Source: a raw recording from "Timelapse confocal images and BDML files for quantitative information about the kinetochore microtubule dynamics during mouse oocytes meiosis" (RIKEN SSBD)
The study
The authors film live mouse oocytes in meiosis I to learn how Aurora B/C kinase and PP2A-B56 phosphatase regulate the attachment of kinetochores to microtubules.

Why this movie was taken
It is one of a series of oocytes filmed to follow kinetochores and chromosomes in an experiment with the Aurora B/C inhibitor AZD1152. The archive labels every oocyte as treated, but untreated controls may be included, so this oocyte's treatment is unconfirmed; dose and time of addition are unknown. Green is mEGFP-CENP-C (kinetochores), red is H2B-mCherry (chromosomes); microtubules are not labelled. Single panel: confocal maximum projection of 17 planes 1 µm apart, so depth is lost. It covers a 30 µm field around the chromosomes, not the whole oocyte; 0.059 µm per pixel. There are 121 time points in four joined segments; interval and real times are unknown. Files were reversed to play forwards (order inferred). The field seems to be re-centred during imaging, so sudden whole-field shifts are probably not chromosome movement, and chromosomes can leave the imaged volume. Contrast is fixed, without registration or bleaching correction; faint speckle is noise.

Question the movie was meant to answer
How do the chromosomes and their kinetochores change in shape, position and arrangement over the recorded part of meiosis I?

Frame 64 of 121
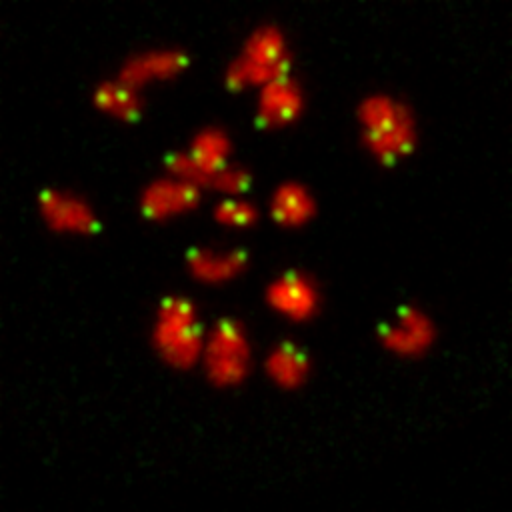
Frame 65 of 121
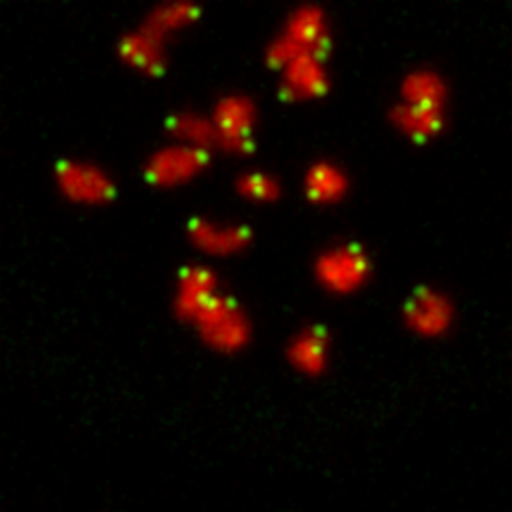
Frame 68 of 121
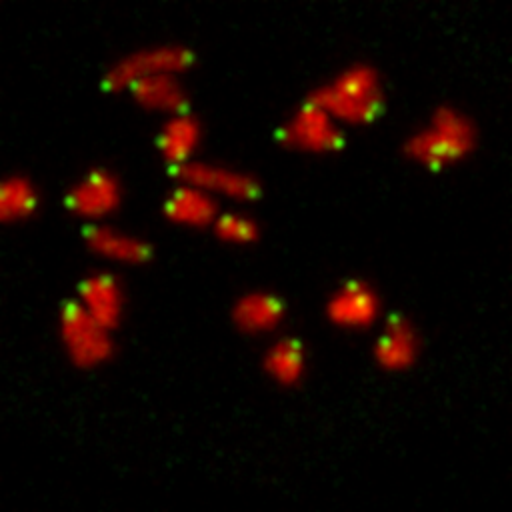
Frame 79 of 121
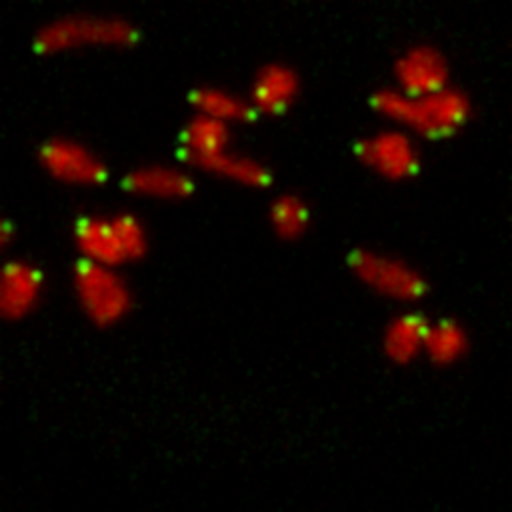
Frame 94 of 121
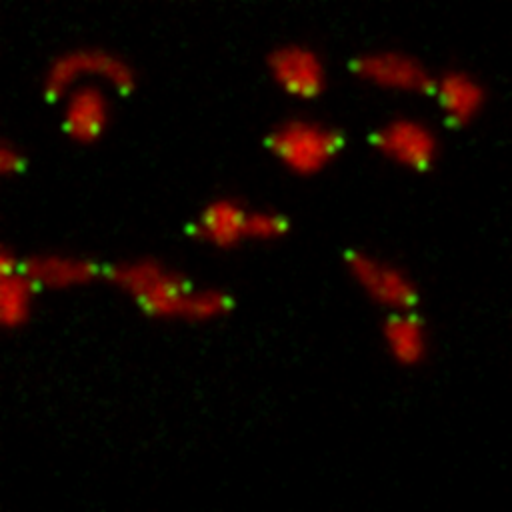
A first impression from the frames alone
Bivalents stretch and share an axis without congressing to an equator. Frames: from about frame 68 several bivalents have CENP-C at opposite ends and thinned H2B. By frame 79 about seven share a rough axis, yet they stay at very different positions along it and never gather into a plate. Known: balanced bipolar pulling is normally accompanied by alignment near the spindle equator. Inference: stretch and congression look uncoupled. This could mean locally anchored fibres, several local poles, weak polar ejection or attachments fixed before congression. Treatment is unconfirmed, so it cannot be assigned to Aurora B/C inhibition.

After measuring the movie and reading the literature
Stretched chromosome pairs strung along their pull, unaligned
In this one mouse egg cell, 8 of about 20 paired chromosomes are stretched into roughly parallel bars, and these lie scattered over about 20 µm along the direction of stretch instead of side by side in a plate.

Three tests that the mechanism needs could not be run: positions in depth, location of the spindle poles, and treatment of the oocyte. What follows is what is seen in projection, in one oocyte, with three sister movies for comparison.

A bivalent pulled from both ends normally settles midway between the poles, so stretched bivalents should stand side by side in a plate across the pull. At frame 79, 8 of about 20 bivalents are stretched, with kinetochores 3.4-5.7 µm apart and directions that agree (order 0.93). Six of the 8 lie more than 4 µm from their common mean along that direction, and the set spans 20 µm. The whole kinetochore cloud is elongated within 14 degrees of the pull in frames 65-88 (13, 37). This arises as stretching begins: in frames 62-66 the spread is equal in both directions (29). A few bars point elsewhere, and order drops to 0.66 in frames 73-77. Almost all chromosomes are in view only to about frame 81; later frames show a partial group still strung lengthwise, then a lump with no visible plate (15).

L9 repeats the arrangement, though with weak order in some windows; L13 does so partly, then forms a rough plate with outliers; L4 goes the other way and forms a plate by about frame 100 (16-18, 29, 37). L4 also shows stretched bars spread over several micrometres before its plate, and its cloud lies only 46 degrees from the bivalent axis in frames 81-88. Stretch before alignment is therefore ordinary. What differs in L10 is the lengthwise direction and its persistence.

A flat plate seen obliquely would need a tilt above 50 degrees and bivalents over 9 µm long, so it is unlikely, but only the stacks can exclude it. Cropping would shorten the spread, not create it.

The best reading is bipolar pull along one axis with failed alignment. Lack of attachment correction under Aurora B/C inhibition is a reasonable cause, untested here: known Aurora B/C loss causes misalignment and failed division (33) and stops re-orientation (28). Other causes of early scattering give lasting misalignment too (36), and Sgol2 loss gives stretching instead of a belt although Aurora activity is raised (32). That most bivalents here remain compact is not explained.

The likely source paper was not readable and the record has no text (5), so absence from it is not shown. Among papers opened, PMC3937256 and PMC3816256 are nearest; what remains new is the measured lengthwise spread of co-oriented bivalents, clear in 2 of 4 oocytes. 'Stretch and congression look uncoupled' fairly describes this oocyte; it is not yet a mechanism. The deciding test is 3D pair tracking with marked poles in verified control and treated oocytes.

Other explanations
1. One flat plate tilted in depth, about 5%. With 16 µm of depth, a 20 µm projected spread along the bivalent axis needs a tilt of at least 51 deg, making 5.7-6.1 µm bars over 9 µm long; the L4 maximum is 5.2 µm in projection (13, 29). Geometry only; a curved or split plate is not excluded; the stacks would decide.
2. Ordinary delay, about 15%. L4 at frame 84 has stretched bars with an axial range of 13.0 µm (4 automatic pairs, some doubtful, 25) and all-foci axial SD of about 6 µm (29) before the plate. So stretch before alignment is normal; the persistence and lengthwise direction here are the differences, and time scales are unknown.
3. Early scattering, early bipolarity or local poles without an Aurora cause, about 20%. The shared axis argues against many independent poles, but off-axis bars exist.
4. Weak polar ejection: not testable; compatible with the above.
5. Light damage or poor oocyte health: not excluded; L4 was filmed for longer and aligned.

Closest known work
Nearest, opened by passages: PMC3937256 (33), Aurora B/C loss in mouse oocytes gives misalignment and failed cytokinesis. Same: no alignment. Differs: univalents or erroneous attachments, no stretch against axial position in the passages read.
PMC3816256 (opened, 22, 32): Sgol2-null oocytes stretch bivalents instead of forming a belt, and congression and bi-orientation are no longer distinct; but Aurora B/C activity is raised. This is the nearest for stretch without order.
PMC5797964 (passages, 36): excess HSET, early scattering never fully corrected; no stretch measure in passages read.
PMC6063951 (passages, 28): Aurora block stops re-orientation of a marked bivalent.
PMC12457643 (passages, 19, 30): stretched bivalents normally align at the equator; stretch varies across the plate with low Kif11.
PMC7363986 (passages, 26): second-hand account of the likely source.
Left as new: only the measured co-orientation of stretched bivalents spread lengthwise, clear in 2 of 4 oocytes (L10, L9).

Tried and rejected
Automatic tracking lost all bars by frame 80 because the field jumps (34); used only for 68-71. First pairing script failed (21); its replacement mispairs in clusters and misses the top bar at frame 79 (25), so it supports only rough comparison in L9, L13 and L4. A check counts some noise as foci in L4 (up to 49), which can inflate its spread; a check removes foci away from chromatin and keeps the conclusion. Stronger-than-normal stretch was rejected: 6.1 µm against 5.2 µm in L4.
Not run: full tracking of every pair, and spread against time from breakdown, since interval and depth are unavailable.
Could processing make it? Projection can hide tilt and overlap bivalents, but not create eight two-ended dim bars with agreeing angles; the crop truncates the spread rather than creating it; no averaging over frames was used for frames 68, 79 and 81; red saturation was zero at frames 76 and 91 (12).

